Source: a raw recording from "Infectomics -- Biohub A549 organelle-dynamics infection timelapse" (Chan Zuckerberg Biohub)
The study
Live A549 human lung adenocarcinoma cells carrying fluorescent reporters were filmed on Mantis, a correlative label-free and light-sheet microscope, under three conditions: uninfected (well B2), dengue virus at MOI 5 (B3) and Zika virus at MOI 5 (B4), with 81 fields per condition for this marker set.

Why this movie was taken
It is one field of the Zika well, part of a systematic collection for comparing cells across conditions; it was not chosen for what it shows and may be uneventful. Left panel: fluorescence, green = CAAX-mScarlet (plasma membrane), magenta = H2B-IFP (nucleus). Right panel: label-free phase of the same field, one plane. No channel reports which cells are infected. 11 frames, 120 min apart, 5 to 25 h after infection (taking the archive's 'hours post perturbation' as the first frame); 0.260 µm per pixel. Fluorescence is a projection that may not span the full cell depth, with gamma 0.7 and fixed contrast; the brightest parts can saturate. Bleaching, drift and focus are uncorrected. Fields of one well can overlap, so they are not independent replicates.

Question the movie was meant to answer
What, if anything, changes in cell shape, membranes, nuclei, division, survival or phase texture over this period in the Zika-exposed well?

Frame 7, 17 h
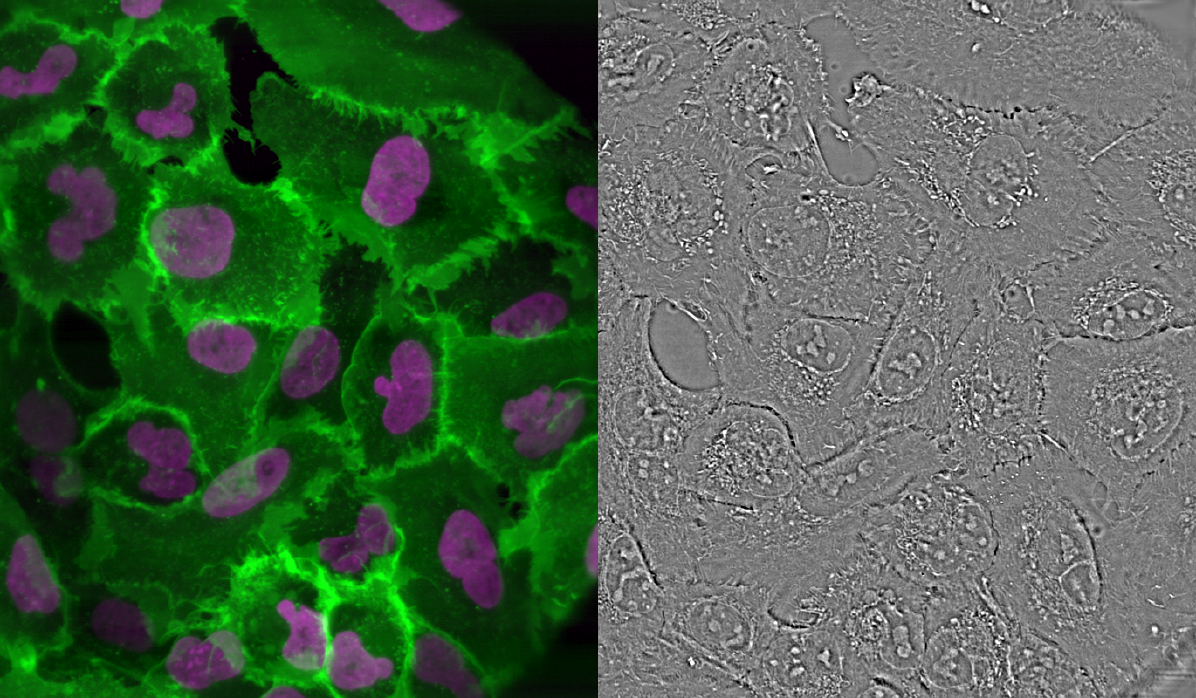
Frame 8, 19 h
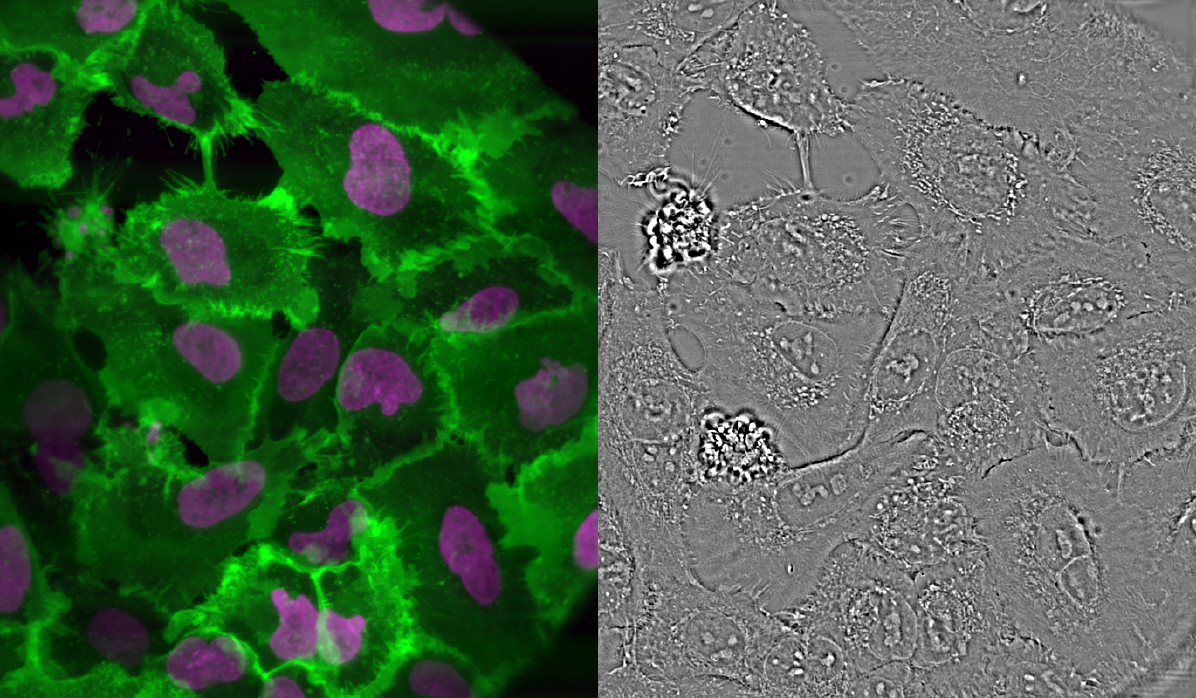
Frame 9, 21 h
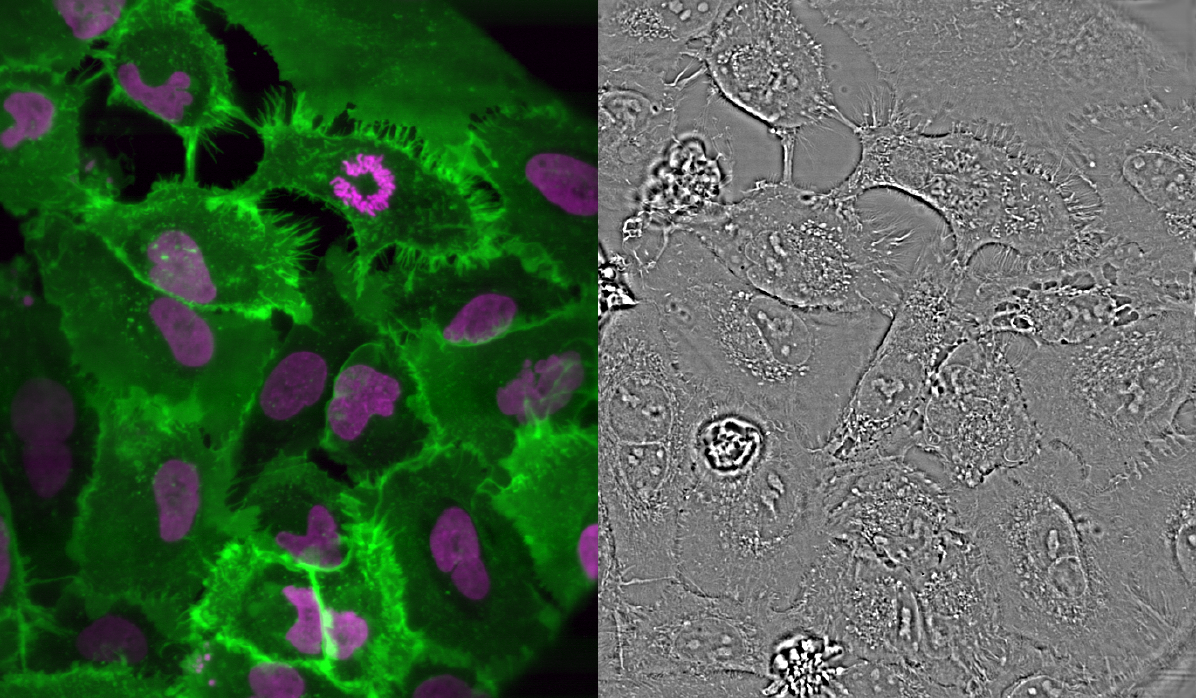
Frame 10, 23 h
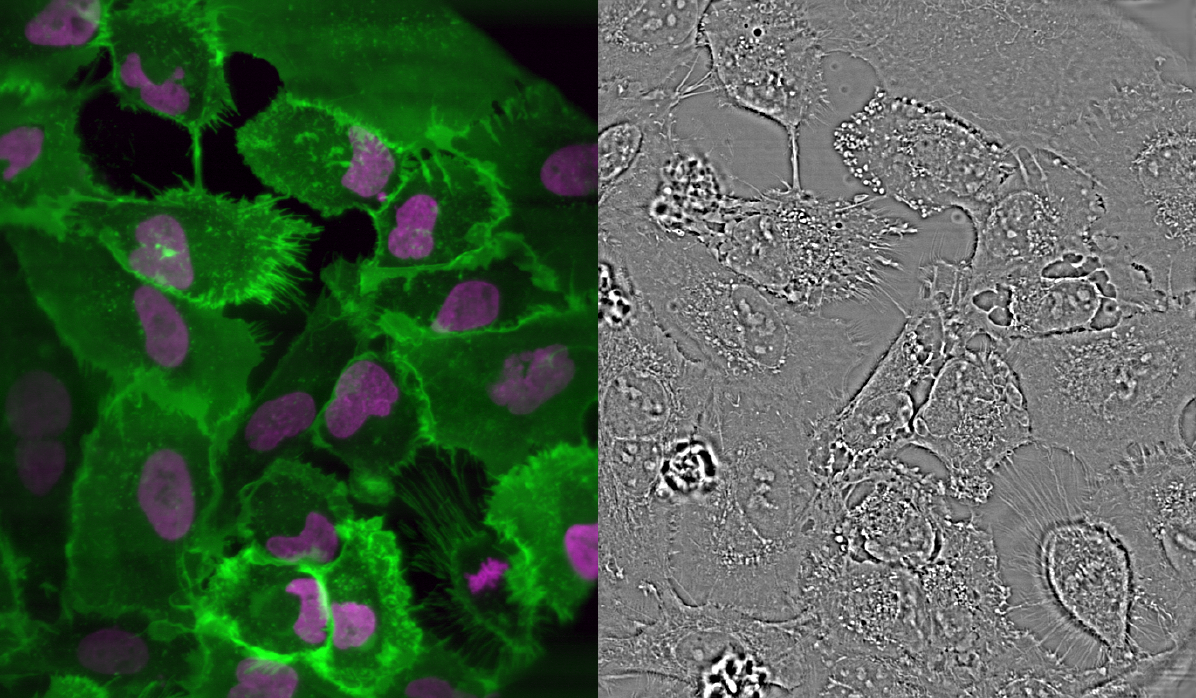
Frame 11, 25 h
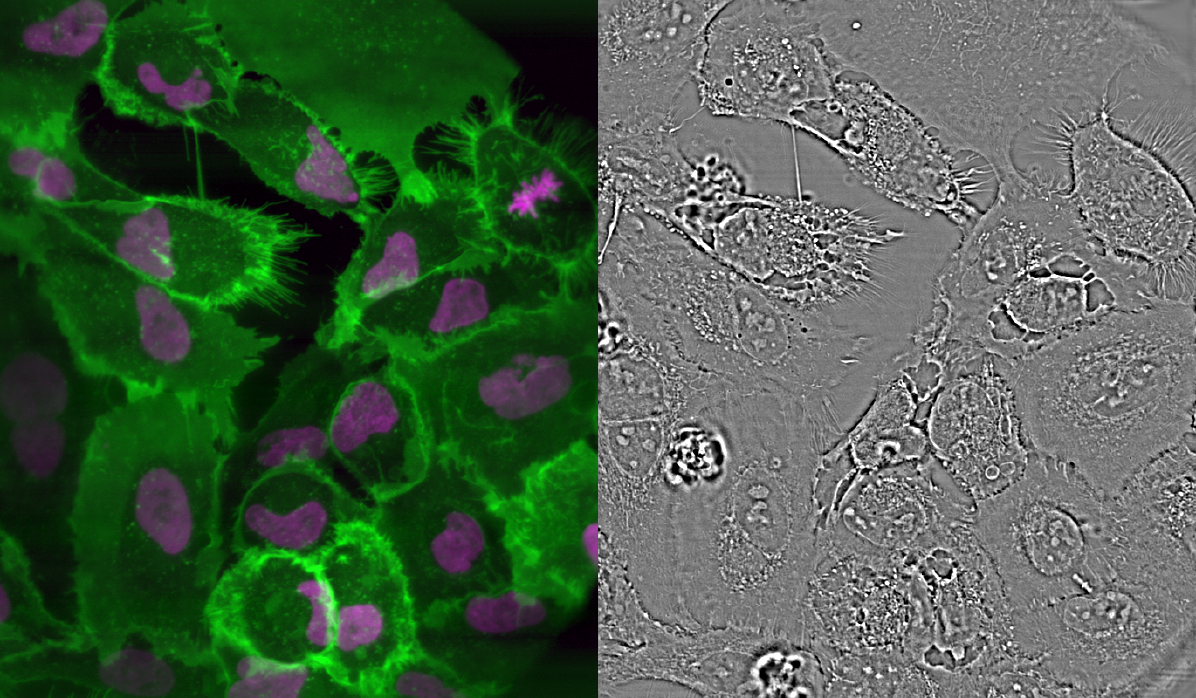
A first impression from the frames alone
Phase-dark compartments appear around one nucleus, enlarge within 2 h and have counterparts in nearby cells. Seen: the right-hand cell gains a chain of dark-centred, sharply rimmed compartments at 21 h that are larger and partly merged at 23 h and still ring the nucleus at 25 h, while CAAX signal stays continuous and the cell remains attached. Similar outlines are seen in other cells by 25 h. My notes record the same texture in another Zika-well field and not in three uninfected fields. Established: Zika can swell ER into large vacuoles in other cell types. Inference: this may be an infection-linked vacuolation phase that precedes death. Against a simple sequence, the cells that died at 19 h showed no obvious vacuoles at 17 h, so death and vacuolation may be separate outcomes.

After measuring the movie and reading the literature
Clear pockets surround nuclei in a few cells
About 20 hours after Zika virus was added, a few lung cancer cells (four clear cases in three filmed fields) formed sharply edged, clear pockets around the nucleus; two uninfected fields showed none, but nobody could see which cells were infected or what the pockets are.

What cannot be tested here comes first. No channel shows infection or labels the ER, phase is one plane, and each condition is one well. Cause, organelle and intracellular position are therefore inferences.

What is seen: the named right-hand cell forms a chain of clear, bright-rimmed pockets around an intact nucleus. They are absent at 19 h, plain at 21 h, larger at 23 h, and fewer and larger at 25 h; total dark area goes 41, 99, 123, 126 µm² from 19 to 25 h. A stricter measure falls at the last step. The counterparts claimed in nearby cells do not hold up: none is unambiguous, and the central ones are at least partly gaps between cells.

Better counterparts lie in other fields. Counting only clear cases, unblinded, there are four cells in three of three Zika fields, and none in two uninfected fields. A detector tuned after viewing gives 28/174 late Zika nucleus-frames against 0/131 uninfected, but only 7 of those 28 look clear, it misses some clear pockets, and looser settings give 3/131 in controls. It supports a difference between these fields, not a rate. The virus-exposed fields also have open gaps that the controls mostly lack, so density or retraction may contribute; against this, Zika fields with gaps scored 0/255 at 5-13 h.

Could processing produce it? Fluorescence is a projection, so a thin CAAX rim or a cleft could be hidden, and CAAX values in pockets and presumed clefts overlap. Phase is a single plane, so pockets beneath the cell cannot be excluded. Persistence over three or four frames in individual moving cells argues against focus or reconstruction artefact for the Zika cells.

Infection-linked vacuolation, probably of the ER, is the best explanation at about 65%. The claim that it precedes death is not supported within the movie: two of two closely followed Zika cells stayed attached for 4 and 6 h. In the dengue field one cell had pockets at 21 h and looked normal at 23 and 25 h. This may show reversal, but it is one cell in one frame, and neither followed Zika cell lost its pockets.

The nearest opened primary paper reports strong vacuolation in Zika-infected myoblasts by EM (PMC7508361), and a review describes time-lapse evidence of ER-derived vacuoles before death in other cells (PMC6971992). The primary time-lapse paper could not be opened. What remains new is a live, label-free sequence in a few A549 cells. Density-matched, blinded scoring of all fields, with viral antigen, an ER-lumen marker, dextran and z-stacks every 10 min, would decide the rest.

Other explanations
(1) Macropinosomes or endolysosomes (methuosis-like), about 15%, counted within the 65% if infection-linked. For: drug-induced macropinosome-derived vacuoles are reported in A549 (PMC9267113, abstract only). Against: no visible CAAX rim, a weak test because fluorescence is projected.
(2) Ordinary stress, density or a well effect, not virus, about 18%. For: one well each; gaps in the virus-exposed fields; similar onset time, 19-21 h, in separate fields. Against: 0/255 Zika nucleus-frames at 5-13 h, when gaps were already present; two uninfected fields on the same schedule lack it.
(3) Extracellular clefts, folds or medium pockets beneath the cell, about 12% for the main and 004001 cells; likely for part of the central pockets. For: single phase plane, CAAX lower inside the 004001 pockets. Against: closed polygonal chains around the nucleus within one cell outline over 3-4 frames.
(4) Phase reconstruction, focus or projection artefact, about 5%. Against: it is local to single cells, persists over 3-4 frames and moves with the cell. The dengue event is one frame only, so this rival is stronger there.

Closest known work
Nearest opened primary paper: PMC7508361. Same: strong vacuolation in Zika-infected human cells. Differs: primary myoblasts, EM at 48 h, infection established. Left as new: label-free time course in A549 of a few cells with infection unproven.
PMC6971992 (review, opened): summarises time-lapse and EM of ER-derived vacuoles ending in paraptosis-like death.
PMC5470047 (Monel et al. 2017; could not be opened; known through citing papers): probably the nearest result overall; HeLa, fibroblasts, astrocytes.
PMC9555206 (opened) and PMC7697661 (opened): vacuoles by EM in infected neural progenitors; the latter also calls them autophagic.
PMC9431523 (opened): Zika in A549, impedance decline and rounding from about 24 h; no vacuoles in the passages returned.
PMC11496782 (opened): label-free JEV-infected Vero cells; perinuclear dark ovals matched to convoluted membranes, a different structure.
PMC9640912 (opened): live ER signal increase in dengue-infected cells.
PMC8121593 (abstract only): vacuoles in monocytic phagocytes exposed to dengue.
My limited searches found no report of reversal in a living flavivirus-exposed cell; that is not proof of absence.

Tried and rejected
Phase SD as a vacuole measure: rises in all wells. Loose detectors: do not separate Zika from uninfected fields. Tuned detector: thresholds were chosen after seeing the data; most hits are not clear pockets and some clear pockets are missed. CAAX profile as proof of position: presumed clefts and the 004001 pockets overlap. Not done: blinded scoring, tracking of every cell, a density-matched comparison, a check of the first reader's note that cells dying at 19 h lacked vacuoles at 17 h, the remaining three listed movies. The 004001 upper-left cell was not tracked; its pockets look less obvious at 25 h than at 21-23 h.

